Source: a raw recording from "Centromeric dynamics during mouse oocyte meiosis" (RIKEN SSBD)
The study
The collection holds confocal time-lapses of mouse oocytes in meiosis, on SUMO, PIAS ligases, Sgo2 and PP2A at centromeres, and on centromeric cohesion. This is one recording of many and was not chosen for what it shows, so it may be uneventful.

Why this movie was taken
The oocyte expresses mEGFP-Rec8f(nc)-mCherry-CENP-C, two tags at kinetochores joined by what is, by its name, a non-cleavable Rec8 fragment. Sister movies use a cleavable version, so this one is presumably the control. Left: fluorescence, a maximum projection of 5 planes 3.9 µm apart; green is mEGFP and magenta mCherry, probably both on the fusion (the archive's colour key seems copied from another set). Right: transmitted light, middle plane. 192 frames, about 2 min apart, 0 to 381.3 min; field 35 µm, 0.138 µm per pixel. The meiotic stage at the first frame is not recorded. 16 frames are missing and black. Whole-field jumps are probably re-centring. Images are smoothed with fixed contrast per channel; bleaching is uncorrected, and the few widely spaced planes can miss spots.

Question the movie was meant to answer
How do the green and magenta signals at kinetochores behave over time, relative to each other, when the linking Rec8 fragment is non-cleavable?

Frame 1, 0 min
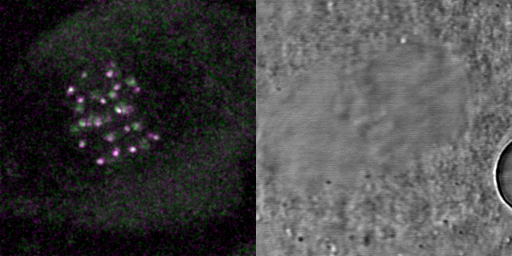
The oocyte is probably in meiosis I, with its chromosomes gathered on a spindle and not yet separated. About 30 kinetochore spots form a loose cluster roughly 12-14 µm across, inside an elongated, organelle-poor zone in transmitted light that is the likely spindle, with faint chromosome texture midway along it. A mouse oocyte in meiosis I has 20 bivalents, each with two fused sister-kinetochore pairs, so about 40 spots are expected; overlap and the sparse planes can hide some. The spread suggests prometaphase, or metaphase bivalents held under tension with homologous kinetochores apart; one frame cannot separate these.

CENP-C, an inner-kinetochore protein, anchors the probe at the centromere. Normally, once the anaphase-promoting complex has destroyed securin and cyclin B, separase cuts Rec8 cohesin along chromosome arms and homologues part. Sgo2-PP2A keeps pericentromeric Rec8 uncut until meiosis II, but Rec8 at the centromere core is protected only until late telophase I, when its cleavage lets sister kinetochores split [PMC8629431]. If a cleavable linker were cut, mEGFP would be freed while mCherry-CENP-C stayed. Here the linker should resist separase, so both tags should remain together through anaphase; native Rec8 is presumably unaffected.

Both tags now mark most kinetochores, consistent with an intact fusion. The balance varies between spots, some mEGFP-rich and blurred, which more likely reflects depth and noise than cleavage.

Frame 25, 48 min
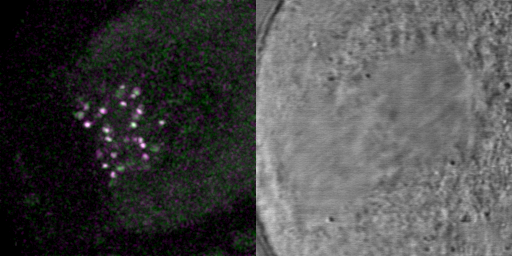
The oocyte is still holding its homologues together in meiosis I: over 48 min the kinetochores shuffle, but the cluster stays about 12 µm long and no two sets draw apart toward the poles. At times they fall into two loose rows several micrometres apart across the spindle midzone, as expected if bivalents are bi-oriented and stretched. This favours late prometaphase or metaphase, although individual pairs cannot be followed.

Meanwhile, the spindle is moving toward the cortex. Measured in one fixed direction, roughly along the spindle, the oocyte edge lies about 26 µm from the chromosomes at 18 min and about 21-22 µm at 48 min. In mouse oocytes, actin and myosin move the meiosis I spindle off-centre so that the division yields a small polar body. Re-centring cannot change this distance, but oocyte rotation or a focus change could.

mEGFP and mCherry stay together at kinetochores, and their balance only flickers. With no anaphase yet, separase is presumably still inhibited, so the linker's resistance to it is untested.

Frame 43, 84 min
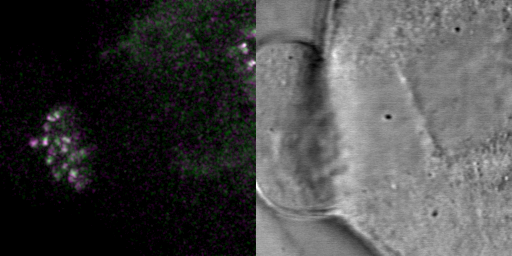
The oocyte has gone through anaphase I and is pushing out its first polar body. The kinetochores still hold two rows across the midzone at 74 min, which confirms metaphase, while the spindle has come to about 17 µm from the oocyte edge. By 78 min they have split into two sets about 18 µm apart, so separation began within those 4 min; the cell outline is still smooth. By 80 min the gap is about 23 µm and by 84 min at least 27 µm, with one set inside a cortical bulge, its broad neck indented on both sides. The other set has moved inward and is partly out of view, so the sets cannot be counted. Separase has presumably cut arm Rec8, letting the spindle pull homologues apart and elongate, while actomyosin shapes the bulge.

mEGFP and mCherry remain together in both sets, in nearly the same proportion as before; the polar-body set looks blurred in both. This is what a separase-resistant linker should do. In sister oocytes with the cleavable linker, kinetochores lose about half of their mEGFP relative to mCherry within roughly 5 min of homologue separation, so centromeric protection does not spare a cleavable linker at this site.

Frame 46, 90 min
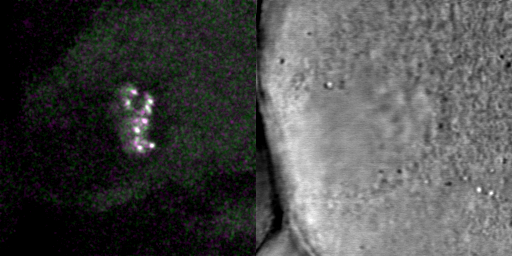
The oocyte is moving from chromosome segregation into cytokinesis. The kinetochore sets stay about 30 µm apart through 88 min, so spindle elongation has slowed or nearly stopped. Meanwhile the indented neck shifts several micrometres inward relative to both sets, leaving the polar-body set deeper inside the bulge. The furrow is probably working toward the spindle midzone as the bulge grows. By 90 min a continuous dark border flanks the oocyte side, but it could be an out-of-focus fold; closure and abscission cannot be judged.

The oocyte's own set, now fully in view, is a compact plate about 9 µm long, roughly across the spindle axis, next to a smooth, organelle-poor zone that is probably remnant spindle. About 12-15 spots are resolved, versus 20 sister-kinetochore pairs expected, so crowding or sparse planes probably hide some.

Both tags remain together here. At 86 min the polar-body kinetochores were also sharp in both, so their earlier blur was focus, not loss. The linker has therefore apparently survived anaphase I.

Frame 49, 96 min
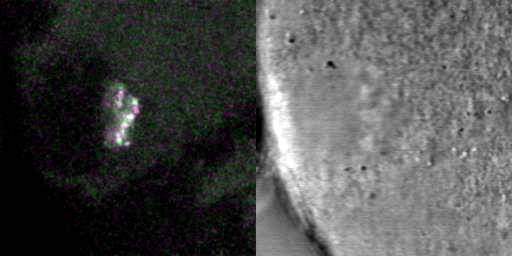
The oocyte's retained chromosomes are staying together in a tight group after anaphase I, with no sign yet of spreading onto a second spindle. Their kinetochores keep a plate about 9 µm long and, by 94-96 min, crowd along one side into a nearly continuous row. This probably reflects close packing as the first spindle is dismantled, though a turn of the plate could look the same. In mouse oocytes chromosomes normally pass to meiosis II without rebuilding a nucleus.

The oocyte's border facing the polar body looks smoother and more continuous from 92 min, with the organelle-poor spindle remnant still between it and the chromosomes. No open neck is visible in this plane, which fits a far-advanced furrow, but focus may have sharpened the border and a midbody link could lie elsewhere; abscission remains unproven.

mEGFP and mCherry still share the kinetochores. Slight green-magenta unevenness comes and goes without mEGFP being lost, so it gives no evidence of delayed linker cleavage.

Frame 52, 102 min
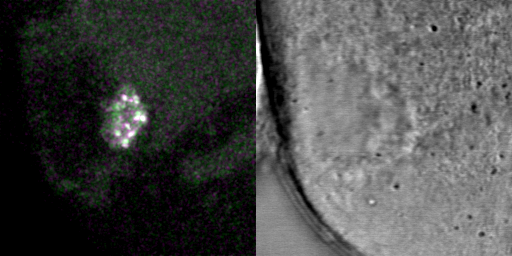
The oocyte's retained chromosomes are gaining the CENP-C fusion as the first division ends: the background-subtracted signal of the whole group rises by roughly half between 96 and 102 min, in both tags, while the cytoplasm changes little. Some of it is diffuse between the sharp kinetochores, so the fusion is probably also binding chromatin, perhaps because Cdk1 activity is low between divisions; that cause is a guess.

The packed plate left by anaphase I is also beginning to loosen, or is turning to show more of its face. Its kinetochores still form the crowded row at 98 min, but by 102 min they make a rounder group, about 8-9 by 6 µm, with separate spots around its rim and a few inside. Tilt is at least as likely as loosening, because the group's length hardly changes and the transmitted-light focus also shifted.

The organelle-poor zone still lies between the chromosomes and the oocyte border, so spindle remnant or a reorganising spindle probably continues to exclude organelles. The border's change from bright to dark is mostly focus and does not show abscission.

mEGFP and mCherry still mark the same group, with only spot-to-spot imbalance. Because both rise together, the linker shows no sign of cleavage about 25 min after anaphase began.

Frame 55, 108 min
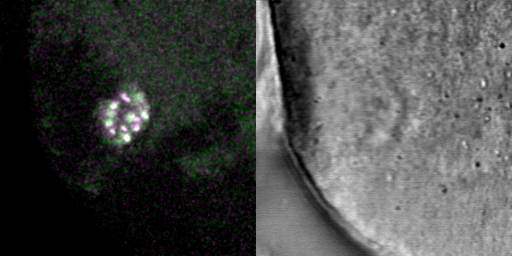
The oocyte's retained chromosomes are still accumulating the CENP-C fusion. By 108 min the group carries about twice the signal it had at 90-94 min, equally in both tags, with bright kinetochores set in a diffuse haze that follows the chromosome group. Clipping of the brightest spots makes this an underestimate.

The group is most likely also turning as a disc rather than scattering. Its kinetochores have gone from an oval about 9 by 6 µm to a nearly round group about 8 by 7 µm, widening mainly after 104 min, with most spots around a rim and a few inside. A disc tilting toward face-on would widen in one direction while its length barely changed. Some loosening is also possible, because the spots are now better separated.

The organelle-poor zone toward the polar body is less distinct, although the chromosomes remain about 13-14 µm from that border. Remnant spindle may be disassembling or its axis may be tilting out of this plane; the transmitted-light focus shift could contribute. Without a microtubule marker, meiosis II spindle assembly remains a guess.

mEGFP and mCherry remain together at nearly all resolved kinetochores. Individual spots lean either way without a general mEGFP loss, so the linker still appears intact roughly 30 min after anaphase.

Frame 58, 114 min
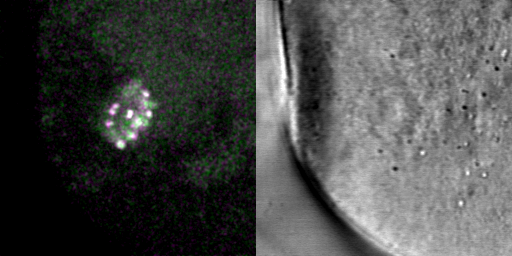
The oocyte's retained chromosomes remain one compact group between the divisions, and the rounding seen up to 108 min has not continued. From 110 min their kinetochores form a slightly longer oval again, about 9-10 by 6-7 µm, with spots still around the rim and a few inside. This weakens steady turning toward face-on. Small back-and-forth tilts, or chromosomes being jostled by microtubules of a forming meiosis II spindle, would explain it better, but there is no ordered metaphase plate yet. The fewer sharp spots at 114 min, with one end blurred, probably reflect depth rather than lost kinetochores.

The group stays about 13 µm from the border facing the polar body, so no clear migration is seen. That border now looks like a double edge, which fits separate oocyte and polar-body membranes, though focus could produce it and abscission remains unproven.

Several rim kinetochores lean toward mCherry at 114 min, but others keep both tags and neighbouring frames vary similarly, so linker cleavage is not indicated.

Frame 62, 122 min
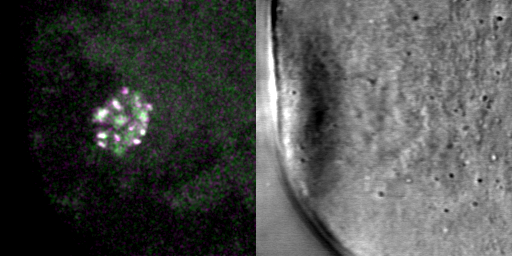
The oocyte's retained chromosomes hold nearly the same arrangement for most of this interval, so they seem to be waiting between divisions rather than being actively sorted. The kinetochore pattern at 114 min largely returns at 118 min, and the 116 min pattern at 120 min. This alternation fits different depths of one stable group, supporting the view that spots missing at 114 min were not lost. It also weakens the earlier idea that microtubules were jostling the group.

By 122 min the group is slightly rounder, about 9 by 8 µm, with some 15-20 spots spread across it and no metaphase II plate. Some spots are elongated or doubled; sister kinetochores might be starting to resolve, but close neighbours would look similar.

The group remains about 13-14 µm from the border. The pale strip beneath that border widens progressively, perhaps as the oocyte-polar-body interface tilts, but abscission remains unproven.

Bright kinetochores still carry both mEGFP and mCherry, with only scattered imbalance, so the linker appears intact at least 40 min after anaphase I.

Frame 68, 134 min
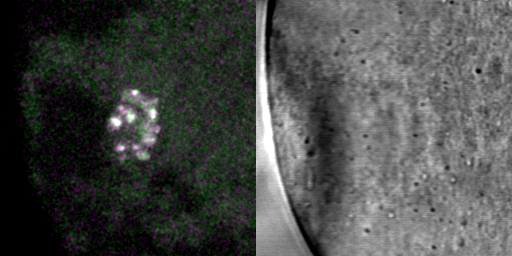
The oocyte's retained chromosomes still wait between divisions, keeping one compact group with no metaphase II plate. Several kinetochores hold their relative positions from 126 to 134 min, notably two bright ones on the side facing the border, which argues against vigorous spindle-driven sorting. By 134 min the group is slightly narrower, about 7 by 10 µm, with more spots along the far rim, perhaps a modest tilt. Doublets are clear at 128-130 min but could be neighbouring kinetochores rather than separated sisters.

The distance from the group to the visible border grows gradually from about 14 to 16 µm, mostly by 130 min, as the pale strip there widens. The dark band between them keeps its distance from the chromosomes, so the oocyte is more likely rotating or its surface relaxing after cytokinesis than moving its chromosomes inward.

Most resolved kinetochores retain both mEGFP and mCherry, with no progressive mEGFP loss, so the linker appears intact at least 50 min after anaphase I.

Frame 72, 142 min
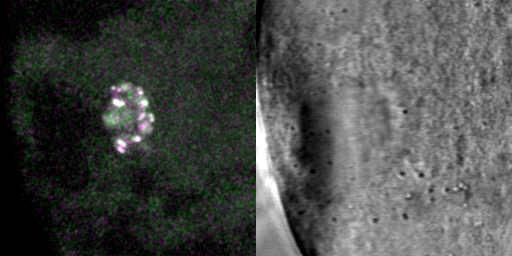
The oocyte's retained chromosomes stay in the same compact group, about 7 by 10 µm, with no metaphase II plate roughly an hour after anaphase I. The kinetochore pattern at 134 min returns at 138 min, and that at 136 min returns at 142 min, so these are again two depth views of one stable group. A close pair at one end, about 1.3 µm apart, is present at both 136 and 142 min. It could be separating sisters or merely neighbours.

From 136 min the smooth, organelle-poor zone between the chromosomes and the dark band is clearer, though the spacing hardly changes. Its earlier fading therefore need not mean that the remnant spindle was lost. A meiosis II spindle could now occupy the zone, but focus alone might reveal it.

A diffuse, mEGFP-leaning haze lies where bright border-facing kinetochores appear at 138 min, so it is probably those spots out of focus, not freed mEGFP. Sharp kinetochores still carry both tags.

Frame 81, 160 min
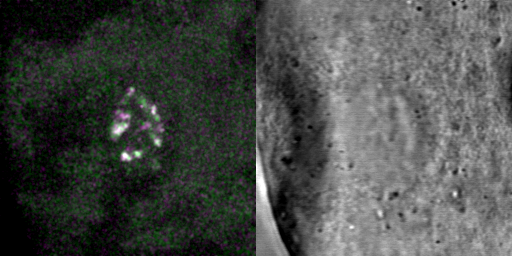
The oocyte's retained chromosomes are beginning to lose the extra CENP-C fusion they gained after anaphase I. Their signal declines slowly to about 154 min, then falls more steeply, and by 160 min it is about two-thirds of that at 142 min; the haze between kinetochores fades most, in both tags. Cytoplasmic signal does not fall with it, so weaker imaging is an unlikely cause. Rising Cdk1 activity before meiosis II could release the fusion, but nothing here reports it.

A meiosis II spindle may be forming at the same time, though the kinetochores have not lined up on a metaphase plate. From about 152 min a curved chromosome texture appears in transmitted light at the group's far side, and by 160 min smooth, organelle-poor cytoplasm extends a few micrometres past it. New microtubules on both sides would exclude organelles this way, but better focus could also reveal such a zone.

The kinetochores still form an oval about 7 by 10 µm, and at 160 min look more like an open ring. They also lie about 2 µm farther from the dark band than at 142 min, so they may be shifting inward, although a tilt of the interface could look the same.

The mEGFP-leaning patch seen earlier comes and goes with sharp, two-tagged kinetochores in the same place, supporting defocus. The linker still appears intact.

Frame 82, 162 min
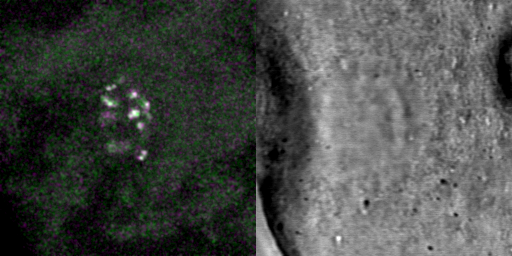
The oocyte's retained chromosomes lose the CENP-C fusion abruptly in these two minutes: the signal of the whole group roughly halves from 160 to 162 min, in both tags together, and the diffuse haze between kinetochores is almost gone. This continues the decline already under way rather than a blur of focus, although another depth view may exaggerate so large a single step. Release of the extra fusion as the oocyte returns to M phase would explain it, but Cdk1 activity is not reported here.

There is no metaphase II plate and no clear movement. The kinetochores keep an overall spread of about 7 by 10-11 µm, but the open ring seen at 160 min is gone: several spots now sit inside the group, and the bright border-facing cluster is replaced by faint haze. With the outline kept, that new pattern fits a different depth view better than rearrangement.

The smooth, organelle-poor cytoplasm beyond the chromosome texture persists despite the altered focus. This modestly supports microtubules forming on that side, but a meiosis II spindle remains unproven.

Two close pairs, each under 1 µm apart, lie at opposite ends of the group. They could be sister kinetochores resolving, or just neighbours. The sharp spots carry both mEGFP and mCherry, so losing signal equally from both is not linker cleavage.

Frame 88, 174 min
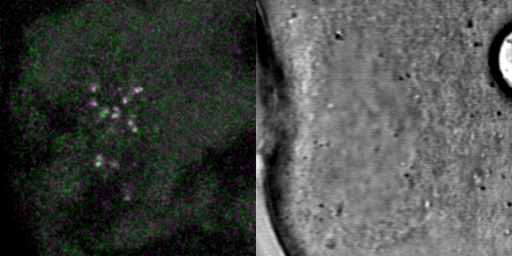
The oocyte is probably moving into prometaphase II, as a second spindle begins to spread its retained chromosomes. By 164 min the kinetochores form two loose rows, and by 168 min the group has lengthened from about 11 to 13-14 µm parallel to the polar-body border, while its width stays near 6-7 µm. The main group is shorter again by 174 min, but a faint, two-tagged spot lies about 4-5 µm beyond it; this may be a chromosome straying toward one end, or a depth effect.

The kinetochores are also still dimming: each bright spot has lost roughly a third of its signal since 162 min, in both tags, and the haze between them is gone. The extra CENP-C fusion gained between the divisions has therefore been shed as the chromosomes spread, which fits re-entry into M phase.

Meanwhile, the organelle-poor zone has grown along the same direction to roughly 20 µm or more. A microtubule-rich spindle lying parallel to the cortex, as in other mouse oocytes at meiosis II, would explain both changes better than defocus alone. The kinetochores have not aligned into a metaphase plate.

mEGFP and mCherry still share most sharp spots. Their balance leans toward mEGFP at 166 and 172 min and toward mCherry at 174 min, so no sustained linker cleavage is evident.

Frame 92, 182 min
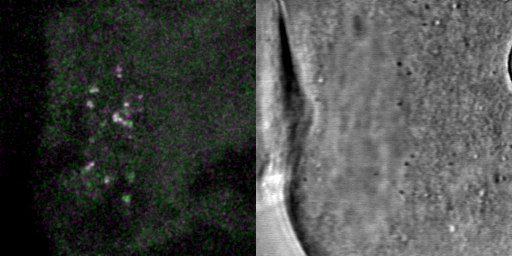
The oocyte now looks convincingly in prometaphase II, its retained chromosomes strung along a spindle but not yet gathered at a metaphase plate. The kinetochore group lengthens from about 15 to 17-18 µm by 176 min and then holds, still about 7 µm wide. The faint outlier at 174 min persists in later frames, so it is probably a chromosome near one pole rather than a depth effect. A second outlier recurs at the opposite end, with a sparse stretch between the larger and smaller groups.

The organelle-poor zone remains elongated along the same line, and faint streaks by 182 min could be microtubule bundles. The kinetochore group also drifts about 2 µm closer to the polar-body border, perhaps as the spindle is drawn to the cortex, though tilt could contribute.

Several doublets under 1 µm apart, including the outlier's, may be sister kinetochores coming under tension. Signal loss has levelled off, and each spot is now about half as bright as a metaphase I spot. That fits fused sister pairs having resolved into single kinetochores, as cleavage of core centromeric Rec8 by late telophase I normally allows [PMC8629431], but bleaching or altered CENP-C binding could contribute. mEGFP and mCherry still share the bright spots, with no sign of linker cleavage.

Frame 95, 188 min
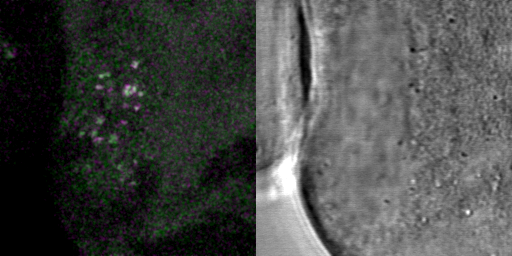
The oocyte remains in prometaphase II: its retained chromosomes are still strung along the probable spindle, with no metaphase plate. The kinetochore group shortens slightly, from about 18 to 16 µm, while staying roughly 7-8 µm wide. Early congression could cause this, but the spots at one end are faint by 188 min, so depth may blur the measurement. Close pairs about 1 µm apart lie across the group at 184 and 188 min, whereas others ran along or oblique to it earlier. If these are sisters, such mixed orientations suggest that they are not yet uniformly bi-oriented.

The organelle-poor zone remains long and parallel to the polar-body border, as a spindle lying along the cortex would produce. The kinetochores shift mostly together with the border, so no further approach is clear.

At 188 min a faint spot with both tags appears inside the polar body, probably one of its kinetochores entering view. Spots in the oocyte also keep mEGFP and mCherry with uneven balance, so the linker still appears intact.

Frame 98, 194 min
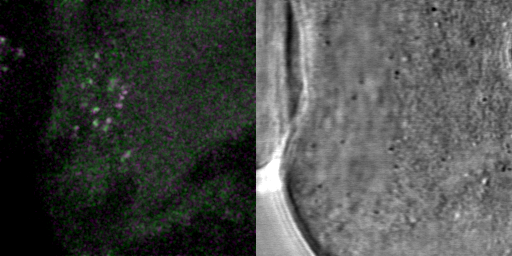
The oocyte remains in prometaphase II, but its retained chromosomes may be starting to congress. Their kinetochores are still strung over about 15 µm at 190 min, whereas at 192 and 194 min most lie in a group about 10-11 µm long, with one outlier about 4 µm beyond it toward one end of the probable spindle. Microtubule capture and kinetochore motors would draw chromosomes together this way. Depth could also hide end spots, since only about 15 are sharp, and no metaphase plate has formed. The outlier is elongated or doubled in both later frames, so it may be a sister-kinetochore pair not yet brought to the middle.

The group and the polar-body border shift together, so there is no clear approach to the cortex. Small granules now seen within the organelle-poor zone probably reflect a focus change rather than spindle loss.

Several two-tagged spots appear in the polar body from 190 min, supporting the view that these are its kinetochores. In the oocyte, spots lean toward mCherry at 192 min but are mixed at 194 min, so the linker still appears intact.

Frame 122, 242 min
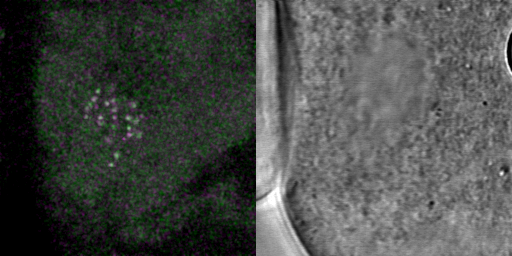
The oocyte's retained chromosomes are congressing toward metaphase II, but have not settled into a tight plate. At 202 min the kinetochores still spread over about 10 µm, with an outlier beyond. By 226 min most form a band about 9 by 5-6 µm, now longer across the probable spindle than along it, as opposing kinetochore pulls and pole-directed ejection would produce. The group is thicker again by 242 min, with a spot pair about 3 µm beyond; this could be a late chromosome or one returning to view.

The organelle-poor zone shrinks to an oval about 11 by 15 µm, and granular cytoplasm fills the strip toward the polar body. The spindle may be compacting or tilting. The border straightens as its distance from the chromosomes grows from about 7 to 10-11 µm, so the earlier approach to the cortex was not sustained, although rotation could contribute.

mEGFP and mCherry still share most sharp kinetochores over 2.5 h after anaphase I. This no longer tests the linker: in cleavable-linker sisters the mEGFP lost at anaphase I largely returns within 1-2 h, presumably because fresh, uncut fusion replaces the old once separase is off.

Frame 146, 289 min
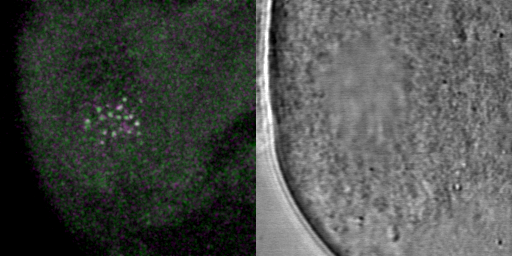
The oocyte's retained chromosomes are continuing to congress toward metaphase II, though slowly and without yet forming a tight plate. The outlying kinetochore pair seen at 242 min is no longer separate at 258 min. It was probably drawn into the main group, although it could lie outside the sampled planes. The kinetochores then hold a loose group about 7 by 7 µm until 281 min, and by 289 min form a band about 7.5 by 6 µm, slightly wider across the probable spindle than along it. One such frame could reflect tilt.

The organelle-poor zone persists and again looks elongated along the cortex at 266 min, so its earlier shrinkage was probably tilt or focus. By 289 min faint streaks run lengthwise near the kinetochores, possibly chromosome arms or microtubule bundles.

The border dents inward beside the polar body at 281 min but is convex at 289 min as the polar body largely leaves view, probably through rotation rather than a new division.

Sharp kinetochores keep both mEGFP and mCherry, several leaning toward mEGFP. With no anaphase II, separase has not visibly acted again on the linker.

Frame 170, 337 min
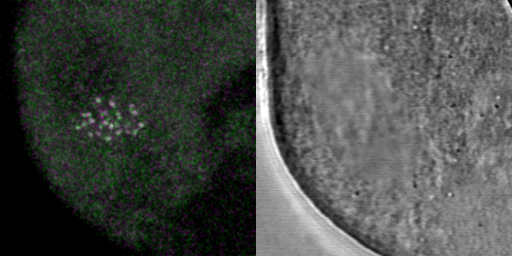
The oocyte's retained chromosomes are now plausibly gathered near a metaphase II plate, after a fluctuating approach. The band seen at 289 min did not hold: from 297 to 327 min the kinetochores span about 8-9 µm across the probable spindle, but anything from 4 to nearly 9 µm along it. From 329 to 337 min every frame shows a narrow band, 7-9 µm across and only about 4-5.5 µm along the spindle. So consistent a run favours congression over a chance tilt. Some spots fall into rough rows about 2 µm apart at 329 min, possibly stretched sister kinetochores.

The organelle-poor zone stays about 18-22 µm long, parallel to the cortex, and now extends on both sides of the kinetochores, as a bipolar spindle with central chromosomes would.

Over 4 h after anaphase I, mEGFP and mCherry still share the kinetochores; the mEGFP lean at 289 min has faded by 337 min. Unfertilised mouse eggs normally arrest here through Emi2, which keeps separase inhibited, so no second test of the linker is expected.

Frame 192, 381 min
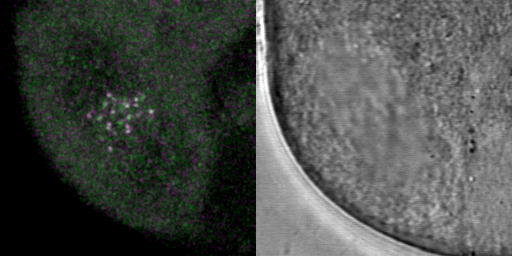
The oocyte is holding its retained chromosomes near the middle of a probable meiosis II spindle, without anaphase II. The narrow band at 337 min lasts until about 345 min, 4-6 µm along the spindle in each frame. After that the full spread ranges from about 5 to 8.5 µm, but mainly because of a few outlying kinetochores: the central four-fifths stay about 3.5-5 µm thick, mostly thinner than at 242-275 min. At 359 and 381 min a spot about 2 µm beyond the group accounts for some of the spread; it could be a chromosome oscillating or still congressing, though depth and tilt remain possible. The plate is thus loose but largely maintained. The organelle-poor zone persists on both sides, with streaks near the kinetochores that may be chromosome arms or microtubule bundles. No second segregation over this time fits Emi2-dependent arrest, but the arrest itself is not shown.

Sharp kinetochores still carry both mEGFP and mCherry to the end, about 5 h after anaphase I. The lean toward mEGFP at 373 min is not sustained at 381 min. The linker was put to the test only around anaphase I, when mEGFP did not fall as it does with a cleavable linker. Shared signal this late adds little, because replacement by new fusion would hide earlier cutting.

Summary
In meiosis I, the spindle holds homologous chromosomes under tension until separase cuts arm cohesin; pericentromeric cohesin stays protected for meiosis II. Here the spindle moved toward the cortex while the oocyte held its kinetochores in a metaphase I arrangement until 74 min. Anaphase I had begun by 78 min, with two kinetochore sets about 18 µm apart, and by 84 min one set sat in a forming polar body. The neck narrowed by about 92 min, though abscission was not resolved.

The retained chromosomes then stayed in a compact group until about 160 min. Their CENP-C fusion signal roughly doubled from 90 to 110 min, in both tags and partly as haze over the chromosomes, then fell about fourfold or more, most steeply between 154 and 174 min. As it fell, they spread to 17-18 µm along an organelle-poor zone parallel to the cortex, probably a meiosis II spindle. From about 192 min they congressed slowly and unevenly. A band 4-6 µm thick held from 329 to about 345 min, and its core largely persisted. No anaphase II occurred by 381 min, consistent with metaphase II arrest, although the arrest itself was not shown.

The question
MEGFP and mCherry stay together at kinetochores before, during and after anaphase I, with no sustained change in their ratio. The key frames are 74 min (before), 78-86 min (homologues apart, both tags in both sets) and 90-108 min (both tags on retained kinetochores). In three sister oocytes with the cleavable linker, the ratio falls from about 0.9 to about 0.3 after anaphase I, halving in about 5 min in the two timed closely, then largely recovers over 1-2 h. The linker here therefore resists a separase activity that cuts its cleavable counterpart, assuming separase was equally active, as homologue separation suggests. The lack of a dip around anaphase is the evidence; two-tagged spots hours later are not, since new fusion could replace cut molecules. Partial cleavage below the frame-to-frame scatter remains possible.

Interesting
1. CENP-C fusion accumulates on the retained chromosomes between the divisions and leaves as they spread for meiosis II, about 85 min after anaphase. mCherry rises and falls similarly, after 70-80 min, in the five sister oocytes examined, cleavable or not. Low Cdk1 activity between divisions may let the fusion bind centromeres and chromatin. Confidence is high for the rise and fall and low for the cause. A Cdk1 sensor, antibody staining of endogenous CENP-C and a phosphatase inhibitor would test it.

2. Meiosis II kinetochore spots are about half as bright as metaphase I spots, in both tags. Fused sister kinetochores may have split, so that each spot is one instead of two; bleaching or weaker CENP-C binding could contribute. Confidence is moderate for the halving and low for the cause. Dense z-stacks with spot counts and a cohesin stain would help.

3. Chromosomes spread along the probable second spindle before congressing, and took about 2.5 h to form a lasting band. Attachments may be corrected slowly, or the expressed probe may disturb kinetochores. Confidence is moderate for the spreading and low for any defect. Tracking with tubulin, cold-stable microtubule staining and uninjected controls would help.

